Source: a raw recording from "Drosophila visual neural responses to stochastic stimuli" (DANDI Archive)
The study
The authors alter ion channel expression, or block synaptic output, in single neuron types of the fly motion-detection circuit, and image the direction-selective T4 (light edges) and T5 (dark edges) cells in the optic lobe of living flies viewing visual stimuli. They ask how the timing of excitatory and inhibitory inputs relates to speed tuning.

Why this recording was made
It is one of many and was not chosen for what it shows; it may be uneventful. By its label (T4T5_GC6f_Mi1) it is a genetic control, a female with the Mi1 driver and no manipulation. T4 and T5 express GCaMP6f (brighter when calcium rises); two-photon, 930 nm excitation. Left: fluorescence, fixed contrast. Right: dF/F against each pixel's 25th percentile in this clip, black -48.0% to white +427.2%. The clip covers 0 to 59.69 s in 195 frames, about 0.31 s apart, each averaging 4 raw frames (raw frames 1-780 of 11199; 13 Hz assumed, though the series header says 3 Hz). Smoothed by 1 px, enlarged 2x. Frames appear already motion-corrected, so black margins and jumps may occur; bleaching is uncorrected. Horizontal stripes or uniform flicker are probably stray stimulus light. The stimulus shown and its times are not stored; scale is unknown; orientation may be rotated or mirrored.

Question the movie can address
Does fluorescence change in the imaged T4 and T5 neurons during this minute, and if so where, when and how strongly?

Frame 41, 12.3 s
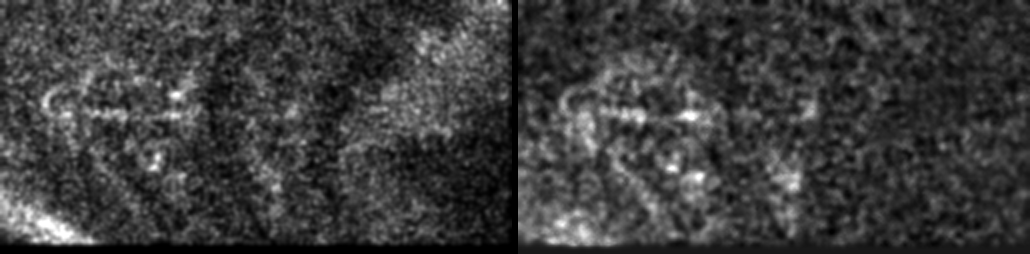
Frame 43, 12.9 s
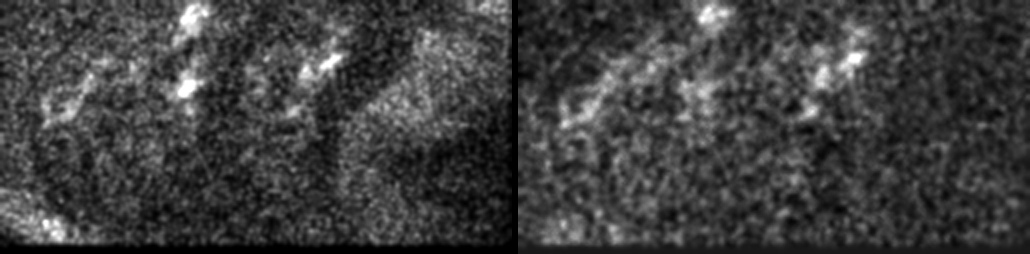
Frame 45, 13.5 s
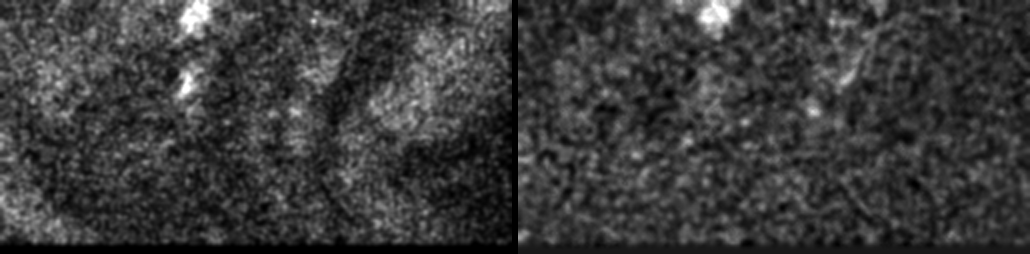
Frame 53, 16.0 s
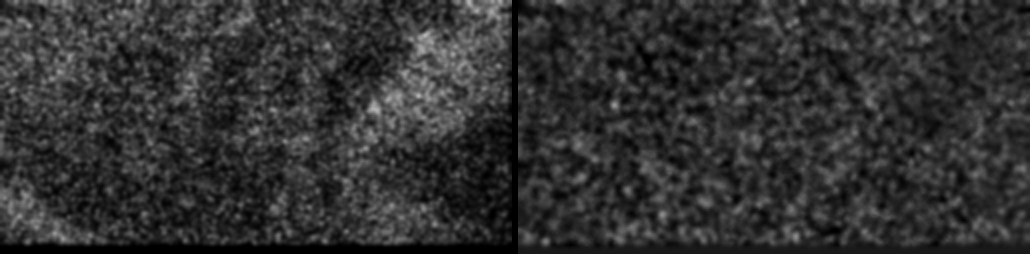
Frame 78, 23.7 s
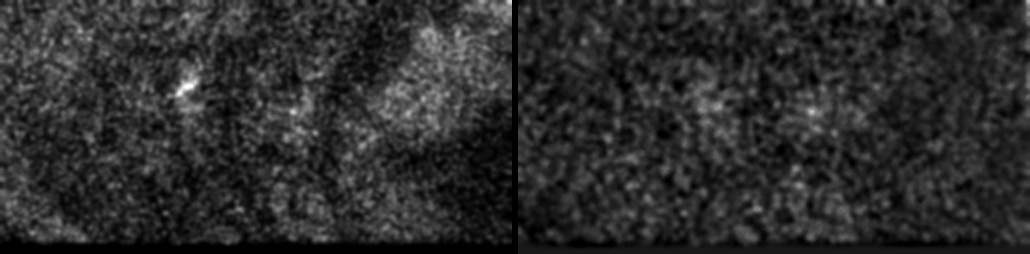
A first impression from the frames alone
The third burst replays the strong part of the first in mirrored time, site by site. Seen: frame 41 (12.3 s) and frame 109 (33.2 s) share the straight neurite, the hook and arch, a thin outer neurite toward the lower margin and the corner peak. Frame 43 (12.9 s) and frame 107 (32.6 s) share the outer oblique/forked process. The field-edge cluster is near its strongest at 13.2 s and already bright at 32.3 s. Each pair of times adds up to about 45.5 s. Inference: the same columns are visited in exactly reversed order at the same pace, which is stronger evidence for a light edge retracing its path than a general outward or inward drift. It also implies that several of these processes respond to both opposite directions, which is unexpected for purely direction-selective terminals and would suit dendrites, axons or orthogonally tuned cells.

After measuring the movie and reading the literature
Two light sweeps cross the cells in opposite order
In this fly, part of one wave of activity in motion-sensing cells comes back about 21 seconds later in loosely reversed order, most simply because a bright edge crossed the screen one way and then roughly the other; the reversal is partial, not exact, and many spots favour one pass.

Three things the claim needs cannot be tested here: the stimulus log is missing, receptive fields were not mapped, and no process can be assigned to a cell type or compartment. The claim of an exact, site-by-site replay also came out against: onset slope is -0.41 instead of -1, outer processes already glow at frames 33-37 outside the mirrored order, and with neighbouring sites pooled the correlation's interval reaches zero (20 tiles, -0.73 to 0.08).

What remains is a loose reversal. T4 cells respond to moving bright edges, and neighbours view neighbouring points in space. Five of five features that I traced recur at the named times: straight neurite, hook, forked process, edge cluster and corner neuropil. Best-matching frames run backwards from 110 to 106. Across 34 sites, early in one burst tends to mean late in the other (rho -0.41), negative in 9 of 9 window choices. The direction in which activity spreads differs by 152 degrees between the bursts (121-173) in the strong window, but 108 (48-146) in a wider one.

Stray light partly reveals the stimulus: the screen brightens, darkens, brightens, darkens and brightens on the same schedule, clearly in 4 of 6 movies. Bursts 1, 3 and 5 fall on brightening. Burst 5's opening repeats burst 1's in forward order (11 sites, rho 0.81), so the method detects a same-direction repeat where there is one. Reversal is clear in 1 of 5 other flies (175 degrees, 159-180), window-dependent in 2 and undetermined in 2, including both other Mi1 controls.

The simplest account is a bright edge moving one way, then roughly back, over a retinotopic array. That is inferred. Edges in four directions are a routine opening block elsewhere (PMC13211874), and multi-direction sweeps with delay correction map T4/T5 fields (PMC8769539, the nearest paper).

Do processes respond to both directions? The 239 shared strong pixels are no more than chance among ever-responsive pixels (238), and 31% of strong pixels strongly prefer one pass. Columns hold T4 cells of all four directions, so mixing suffices.

Averaging four raw frames coarsens timing to 0.31 s, leaving about seven steps per burst; taking the strong excerpt raises the correlation (all windows: -0.11). Neither splicing nor uniform glow made the events. This is expected biology; nothing biological is left as new.

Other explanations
1. Orthogonal sweeps. For: weak rho, onset slope -0.41, wide-window angle 108 (48-146). Against: strong-window angle 152 (121-173); rec_15982733 at 175 (159-180), though that is another fly. About 0.18. 
2. Same direction repeated: that case exists here (bursts 1 and 5) and gives a forward ridge, rho 0.81; bursts 1 and 3 do not. About 0.03. 
3. Artefact (stray light, motion, splicing): smooth glow cannot outline thin neurites and was subtracted; 0 of 194 consecutive pairs are identical and the highest correlation between any two raw frames is 0.78. About 0.02 for the events; averaging 4 raw frames (0.31 s) could blur or coarsen the order but not invent it in both bursts. 
4. Chance ordering, with neighbouring sites counted repeatedly: tile resampling in main cannot exclude it for the site-order test (CI to +0.08). About 0.04 as a full account. 
5. On the 'both directions' claim: single T4 processes responding to both directions, versus oppositely tuned T4 subtypes sharing a pixel, dendrites, blur or imperfect selectivity. Not separable; the latter favoured from established anatomy.

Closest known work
Nearest: PMC8769539 (Henning et al. 2022; opened, passages). Same: GCaMP6f in T4/T5, ON and OFF edges in several directions, retinotopic organisation, receptive-field centres from sweeps in different directions with a 9.6 degree delay correction. Differs: logged and averaged stimuli, axon terminals, no frame-order test. 
PMC13211874 (opened, passages): T4/T5 recordings always began with ON and OFF edges in four directions; the type of stimulus inferred here, another lab. 
PMC5582866 (Haag et al. 2017; opened, passages): direction selectivity about 0.8 within lobula plate layers; here 45% of strong pixels differ by less than 0.33 between passes and 31% by more than 0.5, but layer, compartment and direction are unassigned, so values are not comparable. 
PMC7069908 (review; opened, passages): four T4/T5 subtypes per column, supplying the mixed-subtype account. 
Left as new: nothing biological; only that the stimulus order can be partly recovered from this clip.

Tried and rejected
Exact mirror at equal pace: rejected. Mirror over the whole burst in outer neurites: none (0.00, p 0.54). Removing calcium decay: strong-window ridge no longer significant. Unrestricted site list: rho -0.11, n 39; so the result depends on restricting to the strong part named in the claim. My earlier statement that shared pixels far exceed chance (18 expected) was too generous: against ever-responsive pixels the excess vanishes (238 expected, 239 seen), though that reference set includes both bursts and is conservative. Dark bursts 2 and 4: whole-field frames -0.32 (p 0.016) but sites -0.23 (p 0.30); inconclusive. Light-ramp shape as proof of direction: works in main only. Burst 1 vs 5 control in the others: forward in 2 (rec_15982404 0.53, rec_15983252 0.73), not significant in rec_15983117 (-0.72, n 6) and rec_15982733 (0.58, n 7), too few sites in rec_15982834. First region for the straight neurite missed the line, redone in a check. First script failed on an import.

